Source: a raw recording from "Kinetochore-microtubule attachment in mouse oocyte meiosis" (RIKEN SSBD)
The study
The authors ask how the stability of kinetochore-microtubule attachments is regulated in space and time during meiosis I, and how Aurora B/C kinase activity and bivalent stretching relate to it.

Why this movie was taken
To follow Aurora B/C activity in a live oocyte with a FRET sensor fused to histone H2B, which places it on chromatin. The archive says 500 nM AZD1152, an Aurora kinase inhibitor, was added 1.5 h after nuclear envelope breakdown. The frame of addition and the stage at the first frame are not recorded, and this oocyte may be an untreated control. Left: confocal fluorescence, maximum projection of 5 planes 5 µm apart; green is the donor channel, magenta the acceptor. They are scaled separately, so hue is not a calibrated FRET ratio. Right: transmitted light, middle plane. 47 frames, about 5.03 min apart, 0 to 231.3 min; 0.119 µm per pixel, 30 µm field. Images are smoothed with fixed contrast; bleaching is uncorrected and weak signal may be mostly background. Whole-field jumps are probably microscope re-centring.

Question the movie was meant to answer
Does the sensor signal on the chromosomes change over time, and does any change follow inhibitor addition?

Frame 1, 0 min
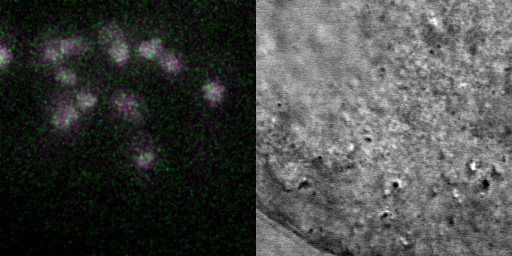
A mouse oocyte in meiosis I carries 20 bivalents, each a pair of homologous chromosomes held together by crossovers and cohesion. After nuclear envelope breakdown, microtubules assemble a spindle around them without centrosomes, and kinetochores capture its fibres. Aurora B/C phosphorylates kinetochore proteins, which weakens microtubule binding and lets wrong attachments be corrected. As homologues are pulled toward opposite poles, stretching is thought to move kinetochores away from the kinase and so help stabilise correct attachments. The H2B-fused sensor reports the balance of Aurora phosphorylation and phosphatase activity on chromatin. In the widely used design of this sensor, phosphorylation lowers FRET, so inhibition by AZD1152 should raise acceptor emission relative to donor.

Here the chromosomes are condensed but not aligned: about ten separate masses, some probably containing more than one bivalent, are scattered over more than 20 µm, with no metaphase plate. Others probably lie outside the field or the imaged depth. Several lie in or beside a smooth, organelle-poor zone within the granular cytoplasm, probably the former nuclear region, and I see no clear envelope or nucleolus. This fits early prometaphase, soon after breakdown, though a late intact nucleus cannot be excluded. Both channels mark every mass, giving a baseline but not yet a reading of kinase activity.

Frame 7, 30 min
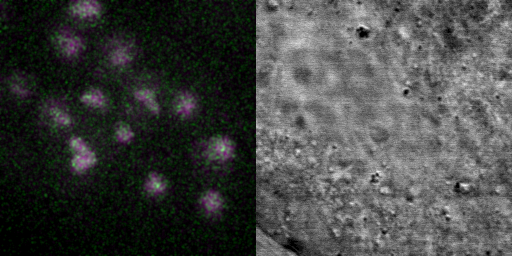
The bivalents stay dispersed and mobile, with no sign of gathering into a belt or plate over these 30 min. Individual masses shift by roughly a micron or more relative to neighbours between frames. Some that began close together, in the arc facing away from the nearby cell edge, appear to separate during the first 20 min, while those nearest that edge keep more constant spacing. About thirteen masses are now in view, several probably brought in by field shifts.

The smooth, organelle-poor zone persists around the chromosomes with a ragged granular border, so organelles have not closed in. In other mouse oocytes, early microtubules nudge chromosomes outward before they are drawn into order, and these uncoordinated moves could reflect that. Microtubules are unlabelled, however, so slow drift within the former nuclear region is also possible.

Both sensor channels still mark every mass. On chromatin, acceptor creeps up relative to donor by roughly 5 to 8% over the half hour. That is the direction expected if Aurora activity fell, but so small a drift could equally come from unequal bleaching or sensor maturation, so it is not evidence of inhibition.

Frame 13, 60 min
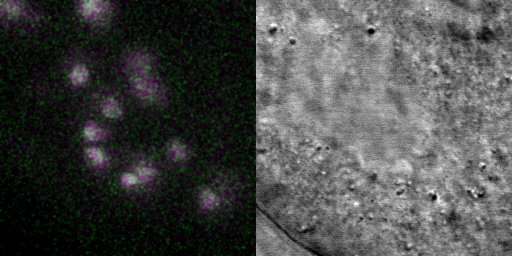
The bivalents are still in prometaphase, but several now surround a chromosome-poor centre instead of being scattered evenly. From about 45 min, two masses near the middle appear to move apart, their spacing growing from roughly 3 to 9 µm by 60 min, although five-minute sampling leaves their identity uncertain. By 60 min the masses nearest the cell edge form an arc along the border of the persistent smooth zone, while others remain well outside it.

In other mouse oocytes, a growing microtubule ball pushes chromosomes outward before they gather into a belt around the young spindle. The clearing centre fits the start of that process, but microtubules are unlabelled, and a projection of chromosomes at different depths could mimic an arc. There is no plate, and the bivalents show no clear sustained stretching.

The acceptor-to-donor ratio on chromatin has levelled off only 5 to 8% above its starting value. In one sibling oocyte the same ratio roughly doubles between about 10 and 50 min, with donor falling as acceptor rises, as strong Aurora inhibition should look. Nothing comparable happens here. The masses that look blurred at times are probably drifting in depth.

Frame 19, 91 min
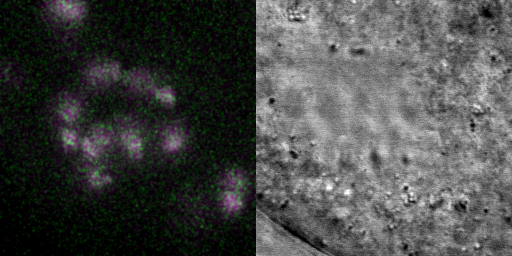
The bivalents remain in prometaphase and are still rearranging around the former nuclear region rather than settling into a plate. The arc lasts until about 75 min, with its members separating and regrouping. Around 80 min chromatin lies across the formerly clear centre, and by 85 to 91 min the masses form a rough ring about 14 µm across around a different, narrower gap. The hollow seen at 60 min was therefore not a steadily expanding space, which weakens the idea of simple outward pushing by a growing microtubule ball.

Early spindle microtubules could be sliding chromosomes over its surface toward a belt, but changing depth in the projection could also redraw the ring. Turning within the image plane explains little of it, because the overall pattern stays within a few degrees of its orientation until 86 min. From 86 to 91 min, however, the whole pattern swings by roughly 14° as a unit, outliers included. At least two outlying groups remain roughly 8 to 9 µm away, so gathering is incomplete. The outlier that now looks two-lobed may be two bivalents, not one being stretched.

Donor and acceptor still coincide, without a further shift that would suggest Aurora inhibition.

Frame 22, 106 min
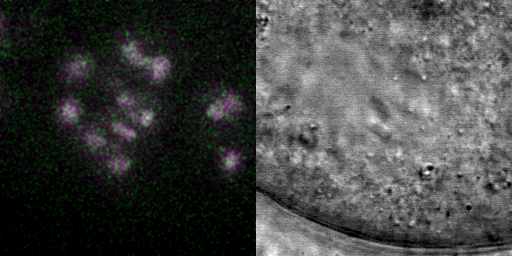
The bivalents are still in prometaphase, and between 91 and 101 min much of their movement is the whole scattered group turning, by roughly 12 to 14° per step in the same direction as just before. Outliers on one side swing away from the cell edge's side of the cell while those opposite are carried out of view, so their capture cannot be judged. From 101 to 106 min the turning slows and local exchanges of neighbours dominate.

At 96 min several bivalents line up in a row about 9 µm long, where transmitted light shows short dark rods side by side, probably individual condensed bivalents. By 101 min the row has split into separate masses, and by 106 min these sit inside a looser group still about 13 by 16 µm. The row was therefore not a lasting plate. Short-lived, unstable kinetochore attachments or sliding along early microtubules could cause this local reshuffling, while flow, a turning young spindle or rolling of the oocyte could turn the group.

A two-lobed outlier still lies about 8 µm from the group. Its neighbour, faint earlier, probably drifted into the imaged depth. Rod-like shapes about 3 µm long mostly reflect orientation and sharper focus, not demonstrable stretching.

Donor and acceptor remain mixed on every mass, with no sustained sensor change.

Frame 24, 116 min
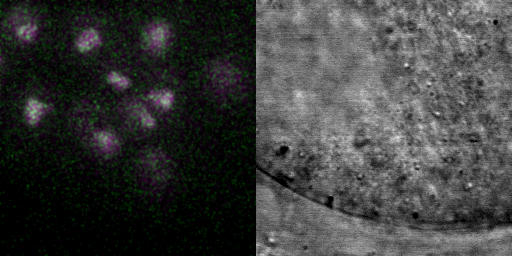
The bivalents are still in prometaphase, without a plate. From 106 to 111 min they rearrange locally. The joined pair on the side away from the cell edge becomes three masses, and the central rods loosen around a small gap, as would fit continued sliding or short-lived kinetochore attachments.

By 116 min the main group appears to spread to about 18 to 19 µm, but this may not be real dispersal. Over the same step the dark rods vanish from transmitted light, the granules and cell edge change, one outlier blurs and another disappears, so the oocyte or focus probably shifted in depth and a different set of bivalents is being sampled. The organelle-poor zone persists. No bivalent shows clear stretching that would suggest stable tension.

Donor and acceptor remain mixed on each mass, and their ratio on chromatin is unchanged since about 60 min. Inhibitor timing cannot be taken from the first frame: if breakdown came just before it, addition would fall near 90 min, yet the sibling with a strong acceptor rise shows it from about 10 min, which would fit a movie that starts later after breakdown. Under either guess, no such response has appeared in this oocyte.

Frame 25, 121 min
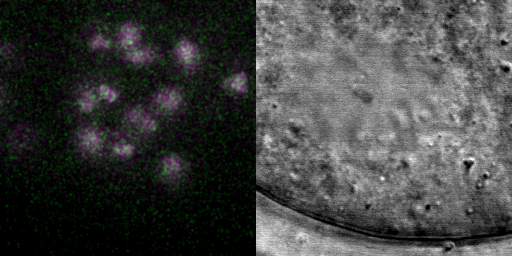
The bivalents remain in prometaphase, and most still occupy the organelle-poor zone in a loose group of about 12 by 16 µm, close to its size at 106 min. The wider spread at 116 min was therefore probably a change in which depth was sampled, not chromosomes dispersing and regathering within five minutes. The transmitted view supports this: the smooth zone is well defined again, the cell edge is sharper, and a dark rod about 2 to 3 µm long coincides with a chromatin mass, as expected for one condensed bivalent.

About a dozen distinct masses surround and fill the zone, some paired closely, with outliers on both sides and no belt or plate. Because the sampled depth changed, I cannot follow individual bivalents across this step or separate microtubule-driven movement from refocusing. None shows convincing stretching.

Donor and acceptor remain mixed on every clear mass, so there is still no sign of a sustained drop in Aurora activity.

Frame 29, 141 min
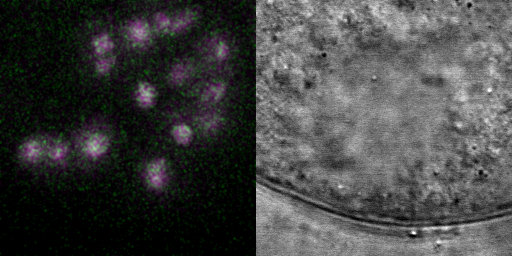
The bivalents are still in prometaphase, and between 121 and 141 min their whole scattered group turns rather than gathers. Neighbours largely keep their arrangement while the pattern swings in one direction by roughly 10 to 14° per step, about 50° in total, in the same sense as the turn that began near 86 min. An outlier beside the group swings around to the side nearest the cell edge. Its distance from one tracked inner bivalent falls from about 8 to 6 µm, mostly in the first five minutes, so local moves are superimposed on the turning.

Coherent turning suggests that a young spindle or cytoplasmic flow carries the bivalents together, but the whole oocyte could be rolling; its round edge would hardly reveal this. Between 121 and 126 min, the step in which granules can best be matched, the cytoplasm turns only about 3° while the bivalents turn about 10°, which argues mildly against rolling of the whole cell in the image plane as the full cause.

By 141 min the masses loosely surround a sparse centre, without a plate or clear stretching. Both sensor channels still mark each mass, with no sustained acceptor gain that would suggest Aurora inhibition.

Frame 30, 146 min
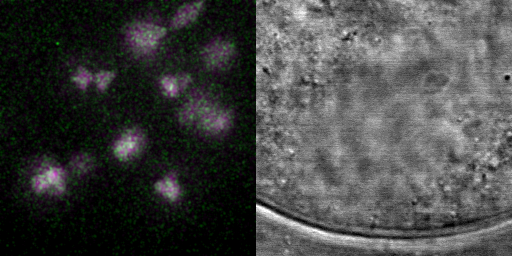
The bivalents remain in prometaphase, and this step shows reshuffling at most, not gathering: the visible chromatin still spans about 25 µm, with no belt or plate. A pair near the zone border goes from lying across to lying along the direction of the cell edge, at an unchanged spacing of about 2.5 µm. The whole pattern turns by only about 8° in the same sense as before, so if these are the same two masses, most of their swing is local, as sliding on early microtubules or brief attachments could produce.

The cell edge and granules also change together, so the oocyte probably rolled or shifted in depth, and apparent mergers and blurred masses may reflect overlap or defocus. The dark rod by one mass now appears as a rounded outline about 3 µm across, probably a bivalent seen at another angle or depth, not one changing shape.

Control mouse oocytes elsewhere began to congress into a prometaphase belt about 2 h after breakdown [PMC4501430], so its absence here makes my early-breakdown guess less certain, or spindle assembly slow. Donor and acceptor remain mixed on every mass, giving no sign of Aurora inhibition.

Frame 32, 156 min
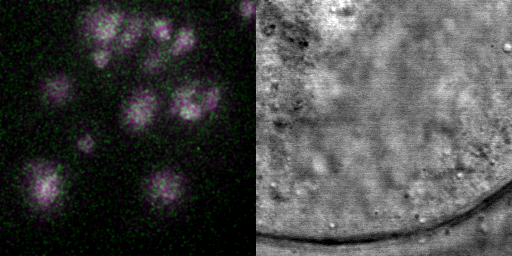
The bivalents remain in prometaphase, but they now move relative to one another rather than simply turning as a group. The shared turning slows from about 10° between 146 and 151 min to none by 156 min. The pair at the zone border separates, from about 2.5 µm to 4 and then roughly 6 µm if I follow the same two masses, so it was probably two bivalents, not one being stretched. A central bivalent moves about 2 µm away from the mass nearest the cell edge and about 3 µm closer to the cluster beside it, while two cortex-side outliers keep their spacing near 14 µm.

Continued steps in the same direction fit early microtubules sliding bivalents, or brief kinetochore attachments. They also weaken rigid turning in the image plane as a full explanation. The cell edge changes contrast, however, so tilting or refocusing could alter these projected distances.

Several masses crowd together deeper in the cell, but there is no belt or plate. Donor and acceptor remain mixed on every mass, with no sustained shift indicating Aurora inhibition.

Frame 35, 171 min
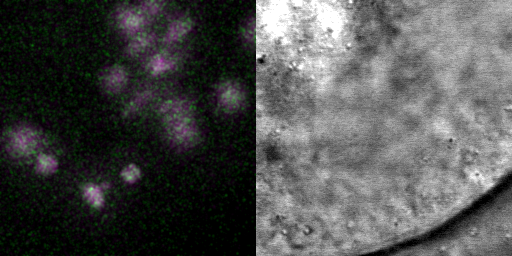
The bivalents remain in prometaphase, and turning of the scattered group again accounts for much of their movement, but the direction has reversed. After the pause near 156 min the pattern swings the opposite way, by about 20° overall in 15 min. Two widely separated pairs of masses, one inside the group and one of cortex-side outliers, swing by roughly 30 to 35°, while their spacings shrink, from about 16 to 10 µm and 14 to 10 µm. That could be partial gathering, but tilting in depth would shorten both, and the cell edge shifts too. A reversal is hard to explain by steady one-way flow; an intermittently turning young spindle, changing flow or rolling of the oocyte all remain possible.

Local movement is superimposed: from 166 to 171 min, a small bivalent moves from about 4 to 8 µm from the inner cluster, toward a cortex-side outlier. The other outlier resolves into two masses, so it probably held two bivalents. A rod-like row about 5 µm long at 161 min is gone by 166 min, arguing against lasting stretch.

Chromatin still spans about 25 µm, with no plate. Donor and acceptor stay mixed, without sustained acceptor gain.

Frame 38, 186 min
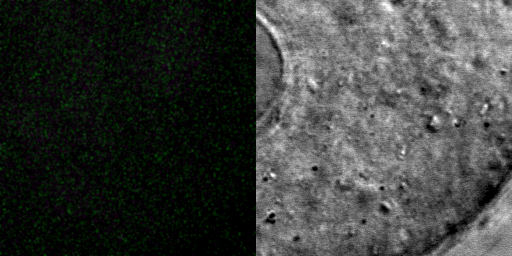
From 171 to 181 min the bivalents are still in prometaphase, and the scattered group keeps turning in the sense it adopted after 156 min. Two cortex-side masses on opposite flanks swing around each other by roughly 12° per step, about 25° in all, while their spacing stays near 21 to 23 µm. Such near-rigid turning fits flow or rotation better than gathering by the spindle. Between 171 and 176 min the granules in the middle plane turn only about 3°, against 12° for the bivalents, so rolling of the whole oocyte in the image plane is unlikely to explain all of it. Inner bivalents form an elongated row about 9 µm long at 176 and 181 min, but masses above and below it, and the distant outliers, mean it is not a plate.

At 186 min distinct chromatin vanishes from both channels together while the cytoplasm and cell edge change abruptly. The imaged depth has probably jumped away from the chromosomes; neither chromatin loss nor Aurora inhibition would explain all this. A smooth, round, sharply bordered body comes into view where a bright, blurred halo lay before, so it was probably present at another depth, perhaps as a vacuole or injected droplet. In a sibling oocyte, a similar body sharpens whenever the chromosomes drop out, then blurs as they return. Sensor activity cannot be judged here; through 181 min, donor and acceptor remained mixed.

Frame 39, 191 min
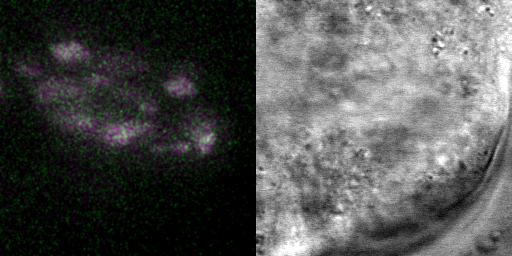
The bivalents are back in view, still in prometaphase, which shows that the loss of chromatin at 186 min came from sampling the wrong depth or position. The smooth, sharply bordered structure has also left the field. Chromatin again spans about 24 µm, close to its earlier spread. Inner masses form a blurred, curved band about 12 µm long beside a chromosome-poor gap, with at least three masses lying apart from it. That could be part of a belt around a young spindle, but blur and the projection could join separate bivalents into an arc, so I would not call it a plate. Organelles still border a smoother zone around the chromosomes.

Individual bivalents cannot be followed across the gap, so neither turning nor stretching can be judged.

Some fainter masses look relatively richer in acceptor, while the brighter ones remain mixed. With weak, defocused signal and separate scaling, this single frame is not evidence of Aurora inhibition; later frames would have to sustain it.

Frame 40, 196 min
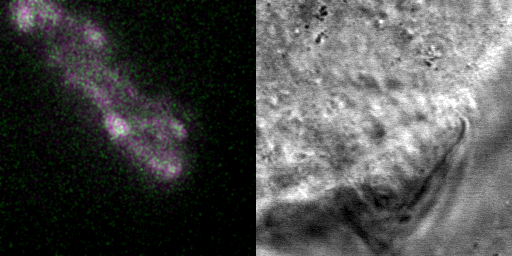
The chromatin has been drawn into one continuous narrow band, at least 27 µm long and roughly 4 to 6 µm wide, running out of the field. The outlying masses that stood apart at 191 min are no longer separate, and the sensor signal in view rises by about 30%, so chromosomes have probably gathered into the band or entered the sampled depth, not merely been seen from another side. A meiosis I plate in mouse oocytes is usually shorter than this, so I would not call it alignment; a prometaphase belt or crowding along a young spindle, seen nearly edge-on, is possible. Four or five brighter masses, probably bivalents or small clusters, sit along the band in hazy chromatin, and its deeper end splits around a chromosome-poor gap.

The cell edge goes from a smooth curve to an angular, folded-looking outline as the granules change, so the oocyte rolled, shifted or deformed locally. Early damage is also possible.

Acceptor does not dominate in the dim haze: its ratio to donor there is no higher than on the bright masses, and on chromatin as a whole it is slightly below its level at 120 to 180 min. This gives no sign of Aurora inhibition.

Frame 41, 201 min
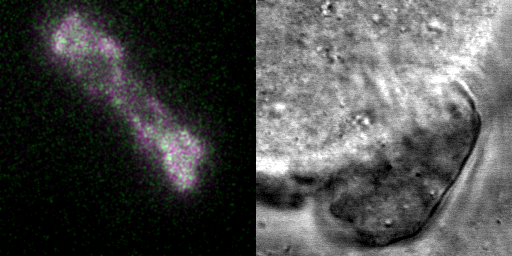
The chromosomes have drawn together at the two ends of the band, which is now a dumbbell about 27 µm long, with chromatin massed at both ends, roughly 18 µm apart, and a fainter bridge about 3 µm wide. Anaphase I could give such a shape, but the evidence is against it: the figure is no longer than the band five minutes earlier, the bridge is unbroken and looped along parts of its length, and no plate preceded it. Crowding of bivalents along a belt or young spindle, seen edge-on, fits better. A sibling oocyte passes through the same bow-tie shape without its ends moving apart.

A sharply bounded bulge, about 16 to 20 µm across, is now clear at the cell edge, and the outer chromatin mass projects over its inner part. Chromatin close to the cortex can deform it, but rolling, refocusing on a curved edge or a damage bleb could contribute. No cleavage is visible, so it is not shown to be a polar body.

Both channels mark both masses. Total sensor signal rises further, probably because more chromatin lies in the sampled planes, with no acceptor gain that would suggest falling Aurora activity.

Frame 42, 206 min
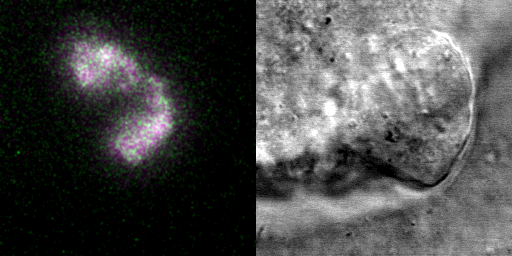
The chromatin is being drawn together, the opposite of the separation expected in anaphase. The dumbbell has become a continuous C-shaped arc, its two massed ends about 11 µm apart instead of 18, around a chromosome-poor gap. Its longest dimension falls from about 27 to 18 µm while total sensor signal is unchanged, so chromatin has folded or contracted and little has left the sampled volume. Tilting of a partial ring of bivalents may contribute, but tilting alone should leave its long axis intact. A sibling oocyte likewise passes from bow-tie to C. Contraction of a belt around a young spindle or bending of the spindle could do this; microtubules are unlabelled.

The bulge persists, but its sharp notch is replaced by a broad, smooth protrusion open to the cytoplasm. The near end of the arc now lies around its base, with no furrow closing, so polar body extrusion is unsupported. Folded edges also appear in two siblings as their chromosomes crowd together, so cortical deformation at this stage need not mean that this oocyte is damaged.

Donor and acceptor remain mixed along the arc, and the acceptor-to-donor ratio has fallen back close to its starting level, the opposite of what inhibition should do.

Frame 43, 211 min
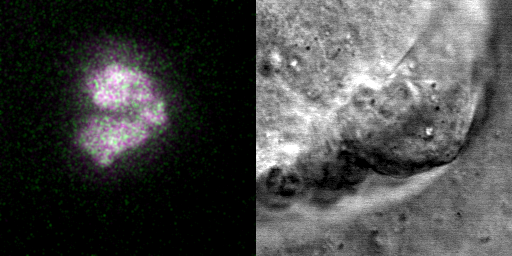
The chromatin keeps folding together, which is the opposite of anaphase. The arms of the C, about 10 µm apart at 206 min, now lie about 5 to 6 µm apart across a narrow cleft, joined at one end, and the longest dimension falls from about 18 to 15 µm. Total sensor signal and chromatin area change little, so the arms have closed on each other without chromatin being lost from the sampled depth. A rigid ring merely tilting would have kept its full length.

Individual bivalents cannot be resolved, so this is not a recognisable plate. Late gathering by a spindle is possible, but the oocyte's edge changes again too: the bulge loses its smooth dome and becomes an angular, granular lobe around the chromatin. Deformation of the cell, carrying its chromatin along, could contribute. Two sibling oocytes also crowd their chromosomes beside a folded edge, and in one the edge later becomes smooth again, so this need not mean lasting damage.

Donor and acceptor remain mixed in both arms, with no acceptor gain, so nothing indicates Aurora inhibition.

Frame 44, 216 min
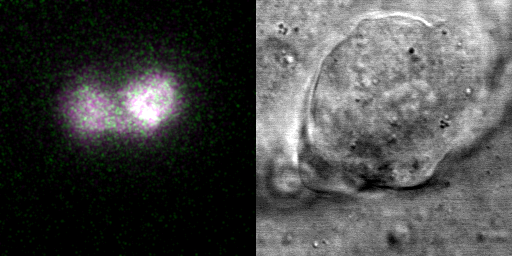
The chromatin now forms two rounded masses with centres about 6 to 7 µm apart, joined by a weak bridge, instead of the two arms of a folded C. The brighter mass carries roughly 60% of the signal, probably because it holds or overlays more chromatin. Total signal is close to its value at 211 min, so this is the same material seen in, or folded into, a new shape. Anaphase I should give two nearly equal sets moving apart; these are unequal, bridged and much closer than the 18 µm at 201 min.

Both masses project inside a rounded, sharply bordered, granular body about 20 µm across, probably the angular lobe of 211 min seen from a new side, or a section through the oocyte near its top or bottom. A small round vesicle, perhaps a bleb, lies beside it. In polar body formation one chromosome set should enter the polar body and the other stay in the oocyte, yet both masses overlie the same body and no furrow separates them. Failed extrusion or fragmentation of a stressed oocyte cannot be excluded, and rolling could account for much of the new shape.

Donor and acceptor brighten together in the brighter mass, whose core is saturated on display, so nothing shows a drop in Aurora activity.

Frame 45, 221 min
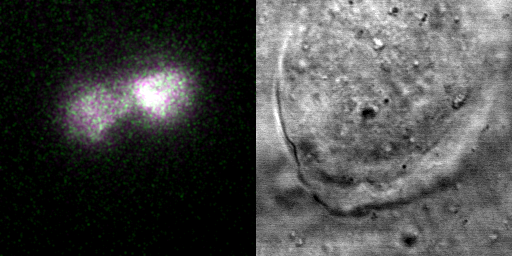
The two chromatin masses are holding together rather than separating. Their centres stay about 7 µm apart while the line joining them tilts by less than 10°, and chromatin signal still bridges them. Progressing anaphase should widen the gap and thin the bridge, so this weakens the polar body reading, although an axis tilted in depth could hide some separation. The bridge could be lagging chromatin, bivalents still linking two clusters, or just overlapping blur.

The surrounding body no longer looks like a separate rounded compartment. Its upper border is not in view, its lower edge is broad and creased, and a smoother rim 3 to 5 µm wide separates part of that edge from the granular cytoplasm. No furrow runs between the masses. The vesicle beside it has blurred, so rolling or refocusing probably contributes, and continued deformation of a stressed oocyte remains possible.

Donor and acceptor stay mixed in both masses. Their acceptor-to-donor ratio is near its lowest of the recording, which gives no support for Aurora inhibition.

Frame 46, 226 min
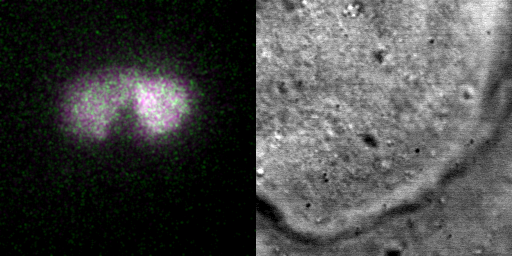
The two chromatin masses still are not segregating: their centres stay about 7 µm apart, whereas progressing anaphase should widen the gap. They now form an arch about 16 to 17 µm across, joined on the side away from the cell edge, with a deeper notch facing it. This recalls the C of 206 to 211 min, so I favour one curved or folded body of bivalents seen from changing angles over two separated sets, though lagging chromatin could also bridge them.

The brighter mass loses its intense core but still carries about 60% of the signal, so its chromatin has spread or turned in view without moving to its partner. That lasting inequality also fits poorly with the equal division of anaphase I.

The surrounding body now extends beyond the field, its creased flank replaced by a broad edge, with no furrow. It looks more like the main oocyte than a polar body, making the separate compartment at 216 min doubtful. Granules changed too, so rolling or refocusing is likely.

Donor and acceptor remain mixed in both masses, giving no evidence of Aurora inhibition.

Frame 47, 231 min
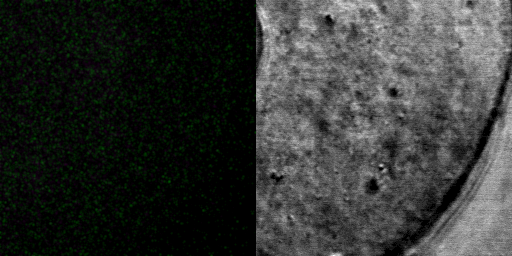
The oocyte's chromosomes have most likely left the sampled volume rather than broken down. Both sensor channels lose the two chromatin masses together within five minutes, leaving near-background signal, while the granules and cell edge are replaced. Aurora inhibition should shift donor against acceptor, not remove both, and bleaching would not redraw the cytoplasm. The same kind of loss at 186 min reversed by the next frame, but with no later frame here, return cannot be confirmed.

The cytoplasm now in view is evenly granular behind a smooth, rounded cortex, without the creases or lobes seen since 196 min. This region looks intact, arguing against general lysis, though local damage around the chromosomes remains possible. A second curved border opposite the cortex lies much where the round body appeared at 186 min, so it is probably the same body brought back into focus by another jump in depth.

The recording therefore ends without a demonstrated plate or completed anaphase. The acceptor-to-donor ratio on chromatin rose by only 5 to 8% early on and had fallen back by 206 to 226 min. Without known inhibitor timing, a modest Aurora response cannot be excluded.

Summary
In meiosis I, microtubules organise bivalents around a spindle, while Aurora B/C phosphorylates kinetochore proteins to release incorrect attachments. The H2B-fused sensor reports the balance of kinase and phosphatase activity on chromatin; in its usual design, inhibition raises acceptor relative to donor [PMC4798973].

From 0 to 181 min the bivalents stayed condensed but scattered in and around a smooth, organelle-poor zone, consistent with prometaphase. They changed neighbours and formed short-lived rows and rings. From about 86 to 151 min much of the group turned in one direction, paused near 156 min, then turned the opposite way until 181 min. Chromatin left view at 186 min and returned at 191 min. By 196 to 201 min it had gathered into one continuous band and a 27 µm dumbbell, which then folded into a C (206 to 211 min) and two joined masses (216 to 226 min), while the oocyte edge bulged and folded. Total signal stayed nearly constant from 201 min as the figure shortened, so the chromatin was drawn together. The masses did not separate and no furrow closed, so anaphase is not demonstrated. Chromatin was lost from view again at 231 min, probably through a shift in sampled depth.

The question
The sensor signal changed only slightly. Acceptor relative to donor on chromatin rose by about 5 to 8% in the first hour, stayed there until about 181 min, and fell back by 206 to 226 min. Two siblings drifted in the same way. A third showed a clear response: its ratio doubled between about 10 and 50 min, with donor falling and acceptor rising, as strong Aurora inhibition should do. This oocyte therefore behaves like the unresponsive ones, and may be an untreated control, though no treatment is recorded for any of them. The small rise and fall could reflect modest activity changes, unequal bleaching or chromatin crowding. The losses at 186 and 231 min affected both channels and say nothing about kinase activity.

Whether any change follows inhibitor addition in this oocyte cannot be answered, because neither treatment nor timing is known. A strong response like the sibling's can be excluded while chromatin was in view; a change of a few percent cannot.

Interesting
1. The scattered bivalents turned together by roughly 8 to 14° per step, one way from about 86 to 151 min and the other way from 156 to 181 min. Granules turned less than the bivalents in some steps, so a young spindle or local flow may carry them. I am fairly sure of the turning and its reversal, but unsure of the cause. Label microtubules, track cortical landmarks in 3D, and compare low-dose nocodazole with actin inhibition.

2. No plate was visible through 181 min, although control mouse oocytes elsewhere began to form a belt about 2 h after breakdown [PMC4501430]. Three siblings also kept scattered bivalents for two and a half hours or more before crowding them together, so the delay may come from shared conditions such as imaging or handling. I am moderately sure of the delay, given the limited depth. Full-depth imaging with a breakdown marker and labelled tubulin, comparing low light with the usual exposure, would test this.

3. Between 191 and 226 min the chromatin gathered into one body and folded while the cortex deformed. Similar gathering and edge folding occurred in two siblings, one of which later regained a smooth edge, so this looks more like a recurring stage than damage peculiar to this oocyte. A contracting belt, a bending spindle or deformation of the cell could explain it. I am sure of the gathering but have low confidence in any cause. Kinetochore, tubulin and membrane labels with securin or cyclin B1 reporters, plus a viability dye, would separate these.

